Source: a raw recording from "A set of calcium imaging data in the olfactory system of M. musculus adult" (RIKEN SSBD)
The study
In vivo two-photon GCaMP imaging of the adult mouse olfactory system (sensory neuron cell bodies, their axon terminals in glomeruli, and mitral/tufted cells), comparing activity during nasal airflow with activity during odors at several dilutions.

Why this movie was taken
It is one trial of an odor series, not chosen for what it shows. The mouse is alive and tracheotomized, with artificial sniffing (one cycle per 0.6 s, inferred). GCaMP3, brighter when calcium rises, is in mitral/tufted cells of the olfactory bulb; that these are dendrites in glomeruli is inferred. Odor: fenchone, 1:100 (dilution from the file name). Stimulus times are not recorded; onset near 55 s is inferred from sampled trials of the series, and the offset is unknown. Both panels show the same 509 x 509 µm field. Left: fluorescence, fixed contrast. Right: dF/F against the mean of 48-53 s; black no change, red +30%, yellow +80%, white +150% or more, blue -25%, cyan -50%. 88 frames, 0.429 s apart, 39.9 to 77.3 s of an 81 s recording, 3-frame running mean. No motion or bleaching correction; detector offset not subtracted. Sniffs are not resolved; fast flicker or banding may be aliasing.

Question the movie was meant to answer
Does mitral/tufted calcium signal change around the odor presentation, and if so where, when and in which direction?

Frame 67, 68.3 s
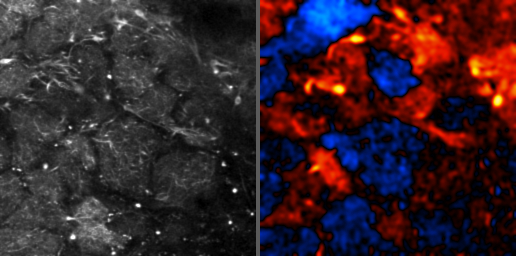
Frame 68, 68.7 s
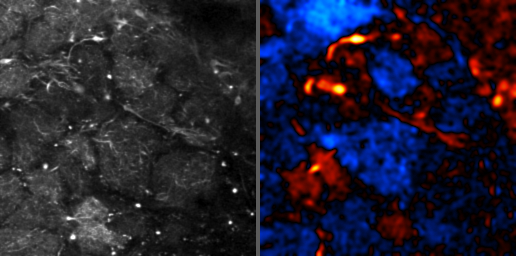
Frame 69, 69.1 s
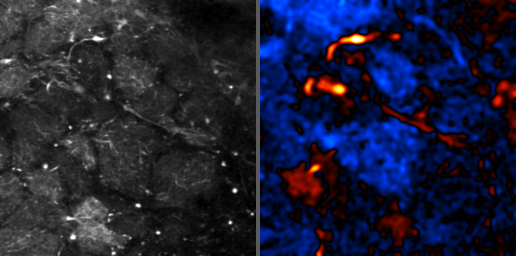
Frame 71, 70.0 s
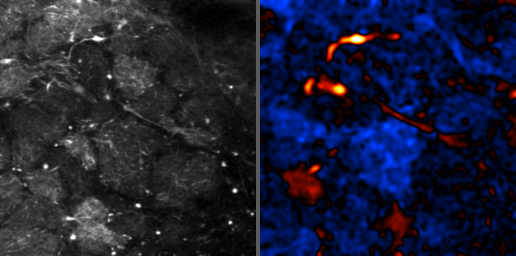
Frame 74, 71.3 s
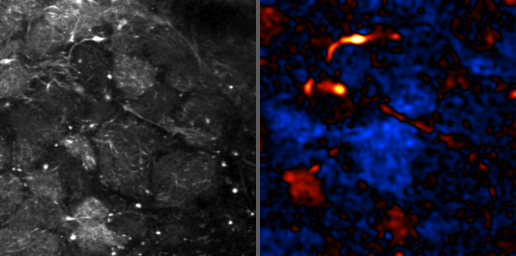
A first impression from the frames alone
A single long process lights up at odor offset and goes dark about 4 s later. Seen: a thin line becomes distinct at 68.3-68.7 s, is clearer at 69.1 s, stays raised through about 71.7 s and is nearly gone by 73.0 s. It is also newly conspicuous in raw fluorescence, while glomeruli on both sides are below reference. The notes mention the strip only during odor and do not explain this line. Inference: it may be a dendrite or axon of one cell carrying post-odor activity between glomeruli, perhaps an external tufted or short-axon cell. Slight axial movement bringing a fiber into focus is the main rival.

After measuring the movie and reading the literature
A thin nerve fibre brightens when odor ends
In all three repeats of the same odor trial, one thin, always-visible fibre in a mouse's olfactory bulb became somewhat brighter as the odor response of its surroundings collapsed and faded about 3 to 5 seconds later, which fits the "OFF" responses already described for some olfactory bulb neurons, although a trial without odor was not available for comparison.

No trial without odor, with another odor, or with another duration was available, and there is no z-stack. What follows concerns one fibre, one mouse, three identical fenchone trials.

When the odor response collapses at about 68 s, most glomeruli drop to or below resting brightness. One thin oblique fibre between the round and large central glomeruli does the reverse. It is not new tissue: it is faintly visible at rest in all trials. In the main trial its middle and right stretch goes from +24% at 66.5 s to +51% at 70.4 s and is back to +1% at 74.2 s. In the other two it goes from +19-22% at 67.4 s to +41-43% at 68.7 s.

Much of what the eye sees is unmasking, because the neighbouring glomerulus dims. That is not all. In 3 of 3 trials the raw step of that stretch (+3.8, +4.3, +1.5 gray units) exceeds every fluctuation of the same measure during the odor plateau (at most +0.8) while both flanks fall. Same-shape lines placed elsewhere almost never match it: 1 of 31,622.

Several measurements go against a clean story. The left end shows no raw rise in any trial. Only 6-7 of 8 sub-segments rise, 4-6 with another reference window. F9 is weak, and a 0.4 px shift could make a step of its size, though not F7's or F8's. The fibre is already 18-35% brighter during odor; bleed-through may account for most, but a real odor response is not excluded. Focus change is unlikely: width barely changes and stable puncta and other resting fibres mostly dim.

Processing cannot create the step: there is a fixed contrast and a 3-frame mean, which blurs timing by about one frame, and I measured the gray panel rather than the color map. The color map exaggerates isolation by turning falling flanks blue.

'Single' is wrong for the field: an arc at upper left jumps more strongly. The strip at right is odor-excited and its lower part merely stays slightly raised; continuity is unproven. No travelling signal is shown.

The likeliest biology is a mitral/tufted dendrite with an OFF response; rebound is inference. The nearest known result is PMC3578271: 3% of responding juxtaglomerular cells are OFF. Mitral cells occasionally are too, but none in almost 1000 external tufted pairs (PMC4219419). The source paper was unreadable and the record is silent. This is a modest new case of a known kind.

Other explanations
1. Sustained odor response unmasked as neighbours dim. For: raw line +18-35% during odor; most of the visual jump is falling flanks; leftmost part has no raw rise. Against: further raw step in middle and right stretch, 3 of 3. About 12% as the whole account; it contributes to appearance.

2. Axial or lateral movement. For: no z-stack; odor-locked movement could repeat; 0.4 px shift could give F9's step. Against: steps in F7 and F8 are about twice what such a shift gives, sigma nearly constant, puncta and other fibres not brighter. About 5%.

3. Axon or short-axon-cell process carrying activity between glomeruli (first reader). For: thin, straight, at a glomerular border. Against: record says mitral/tufted GCaMP3; no propagation shown or resolvable at 0.43 s with a 3-frame mean. About 10% for identity.

4. Vessel edge or hemodynamics. For: dark band along its lower side. Against: narrow bright ridge that rises while surroundings fall. About 1%.

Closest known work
Nearest: PMC3578271 (opened): juxtaglomerular neurons show transient calcium rises at odor offset, verified with several stimulus durations; 3% of responding cells and 2% of responding glomerular regions were OFF. Same: offset-locked calcium rise in the glomerular layer. Differs: dye-loaded somata; here one fibre, fixed duration. Left as new: only that such a rise can be seen along one thin process, 3 of 3 trials.

PMC4219419 (opened): mitral cells occasionally show off-responses (citing Davison and Katz 2007, Kato 2012); none in almost 1000 external tufted cell-odor pairs, which makes an external tufted identity less likely.

PMC5890244 (opened passages): sister M/T cells of one glomerulus respond with opposite polarity; electrophysiology of odor responses, not offset.

PMC6397952 (opened passages): some M/T cells signal concentration decrements; spikes, not dendrites.

PMC8059884 (opened passages): diverse and suppressive glutamate and calcium responses in M/T dendrites; no matching offset-excited process in the passages read.

PMC3610170 (opened passages): apparent offset responses can come from sniff bursts in awake mice; here sniffing is artificial (inferred).

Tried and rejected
First straight-line ridge trace jumped onto a flank; redone from the post-odor map. One script failed on array shape and was rerun. Unmasking alone was rejected for the middle and right stretch but cannot be rejected for the left end. 'Single process' was rejected: the upper-left arc jumps from +47-67% to +145-167% at offset. Bars at left were rejected as offset events (already about +145-175% during odor). Two odor-suppressed glomeruli also rise at offset, but that is recovery. The strict minimum-over-trials map shows the line only faintly because F9's step is small. The resting-ridge detector missed this line, so it served only as a control on other fibres.

